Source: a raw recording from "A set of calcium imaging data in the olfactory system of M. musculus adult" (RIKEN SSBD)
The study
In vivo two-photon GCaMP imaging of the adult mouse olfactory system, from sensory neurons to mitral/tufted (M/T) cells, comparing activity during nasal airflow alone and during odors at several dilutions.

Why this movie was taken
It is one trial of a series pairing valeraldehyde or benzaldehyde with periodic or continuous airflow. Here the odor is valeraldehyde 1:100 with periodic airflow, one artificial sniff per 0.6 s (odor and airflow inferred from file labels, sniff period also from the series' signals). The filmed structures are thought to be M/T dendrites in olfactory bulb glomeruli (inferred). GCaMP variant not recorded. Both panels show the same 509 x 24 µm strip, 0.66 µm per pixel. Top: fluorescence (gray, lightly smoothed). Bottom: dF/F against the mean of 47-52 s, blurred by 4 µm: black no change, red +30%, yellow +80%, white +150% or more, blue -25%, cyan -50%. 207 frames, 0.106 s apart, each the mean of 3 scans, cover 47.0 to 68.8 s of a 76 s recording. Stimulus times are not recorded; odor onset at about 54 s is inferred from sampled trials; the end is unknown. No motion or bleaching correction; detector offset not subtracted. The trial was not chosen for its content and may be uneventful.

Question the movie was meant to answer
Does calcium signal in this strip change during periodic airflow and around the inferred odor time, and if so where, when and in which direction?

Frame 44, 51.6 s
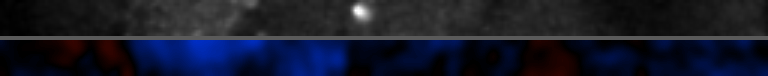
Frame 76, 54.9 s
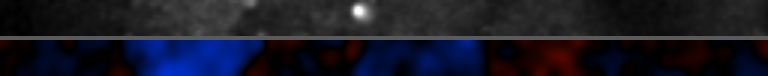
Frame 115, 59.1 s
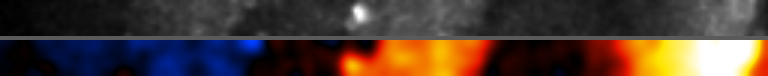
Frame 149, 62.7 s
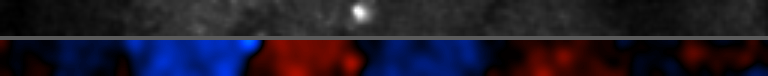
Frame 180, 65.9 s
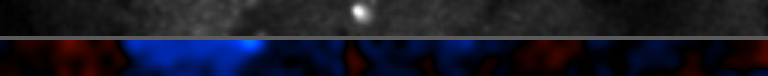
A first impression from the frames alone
One odor-driven region holds a tonic core beside a fully sniff-gated flank. Seen: the core stays at or above about 80% between sniffs, while the kymograph on its near flank swings from about 80-90% down to roughly 20-40% with every sniff. The first gap on the flank stays relatively high and later gaps fall lower, so gating there sharpens over the first sniffs. Both parts start and stop together. Inference: two abutting glomeruli with different receptor affinity, tufted versus mitral dendrites, or core-shell differences in inhibition could split one odor input into a sustained and a phasic output. Out-of-focus light from the core would add a floor to the flank, so it would not create the deep gating. Indicator saturation in the core could exaggerate the difference.

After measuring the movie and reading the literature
Tonic core and gated flank: a display effect
An odor-activated patch that looks steady in its centre and pulsing at its edge actually pulses with nearly the same proportional rhythm throughout in all three trials with this odor; the centre is just brighter, and the color scale hides much of its pulsing.

What cannot be tested comes first: cell type, glomerular borders and lower odor dilutions are beyond these files, all movies show one strip, and the source paper was not found.

The first reader saw one odor-driven region with a steady core and a flank pulsing with every artificial sniff, and proposed two kinds of mitral/tufted output from one input. The colors were read correctly but do not mean that.

The panel shows absolute dF/F and turns white above 150%. I recovered unclipped fluorescence from the gray panel. In the core, valeraldehyde drives dF/F to about 230%, falling to about 93% between sniffs; in the near flank it goes to about 100%, falling to about 35%. The core therefore swings more. It looks tonic because the top of its swing is clipped and its trough is still yellow.

The informative quantity is the fraction of the response left at the trough. It is 0.34-0.37 on the flank and 0.39-0.43 in the core, and nearly flat in the other two valeraldehyde trials. With all positions weighted equally, one time course carries 99.3% of variance in 3 of 3 trials, and a scaled copy of the core explains 97-98% of the flank. The test is not blind: the middle responsive region falls to 0.05 in the same movie, and an injected 20% tonic component would give a difference of 0.13-0.18 against the observed 0.02-0.06.

Against this reading, a small residual remains. The flank falls 0.04-0.06 of peak lower in 3 of 3 valeraldehyde trials, its fit errors exceed baseline noise, and it decays slightly faster in 86 and 87. In benzaldehyde the difference is absent or reversed (0 of 3), which argues against a fixed split by cell kinetics. Weak suppression under a dim flank or mild indicator compression may contribute; neither is proven, and a tonic part of about 10% cannot be excluded.

Gating does not sharpen specifically on the flank. In 86 and 87 the first gap is shallower in flank, core and middle region alike; in 84 it is not. A short first interval accompanies it in those two trials, but two benzaldehyde trials show a shallow first gap without one, so its cause is open.

Averaging three scans, 4 um blur and averaging across the strip soften troughs everywhere and could hide fine patches, but would not create proportionality between regions some 40 um apart. Scattered core light could, and would be equally ordinary.

Nearest known work (PMC6597857) shows different cell types differing in inhalation timing; this movie adds no clear case. The flat ratio was the reader's own stated refutation, met to within about 0.06.

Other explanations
1. Two glomeruli, tufted versus mitral dendrites, or core-shell inhibition giving sustained and phasic outputs. For: repeatable small valeraldehyde residual; slightly faster flank decay; mild ratio rise near x = 672-680 (0.36 to 0.41 in 86). Against: far smaller than claimed; vanishes or reverses with benzaldehyde. Needed tests (depth stack, cell-type-specific GCaMP, lower dilutions) cannot be run here. As main cause about 3%.
2. Compressive indicator in the core. For: residual only with the stronger odor. Against: at low core dF the two odors do not share one flank-core relation (slope 0.36 versus 0.33 with negative intercept). Contributor to the residual only, about 25%.
3. Small subtractive neuropil or surround suppression under the dim flank (intercept about -0.004, roughly 4% dF/F). Adding the separator trace did not improve the 86 and 87 fits (R2 0.9828 to 0.9829; 0.9804 to 0.9804); in 84 it helped slightly (0.9819 to 0.9838). Contributor, about 45%, source unknown.
4. Motion or repeated frames. No duplicates. Spot x in 86: 29.85 baseline, 30.05 odor, 29.07 afterwards (0.8 px, about 0.5 um, late drift); its 2 px y change during odor probably comes from the adjacent region lighting up, since it reverts (inferred). Unlikely.
5. Out-of-focus core light making the flank signal. It predicts a proportional copy, so it is not excluded and would be equally ordinary. The first reader's argument that it could not create deep gating fails, because the core itself is deeply modulated.

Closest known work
Nearest opened: PMC6597857 (passages read). Artificial inhalation with two-photon GCaMP imaging in mouse bulb. Same: inhalation-linked transients from glomerular neuropil and M/T cells; cell types in one field differ in latency and duration. Differs: compares cell types at 0.25 Hz, not positions inside one region; the passages read show no core-flank split. Nothing substantial is left as new.
PMC6175855 (passages read): one neuropil signal per glomerulus. Differs: mainly sensory axon input and optogenetic stimulation.
Not opened, search-result opening only: PMC5890244, sister M/T cells of one glomerulus respond with diverse time courses, which the first reader's idea would have extended to dendritic neuropil; PMC8270923, different presynaptic patterns within single glomeruli of Xenopus larvae; PMC7378796, respiration-locking of sensory and projection neurons.

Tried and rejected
Recovering hidden gray offset and unclipped dF (worked). Frame-sampled ratios, then spline peaks to limit aliasing of a 0.6 s cycle by 0.106 s frames; the residual is smaller without interpolation in 87 and 84. Background trace for the residual (no useful gain). The first SVD was dominated by the bright core, so it was repeated with equal weights. Controls: the ratio finds a truly gated region (middle, 0.05 in 86) and injected tonic components. In 82 the spline peak finder missed a late peak, leaving 6 gaps. A short first interval as the cause of the shallow first gap: fits 86 and 87 (0.49, 0.48 s) but not 82 and 83 (0.61, 0.60 s), so left open. First script failed on an import.

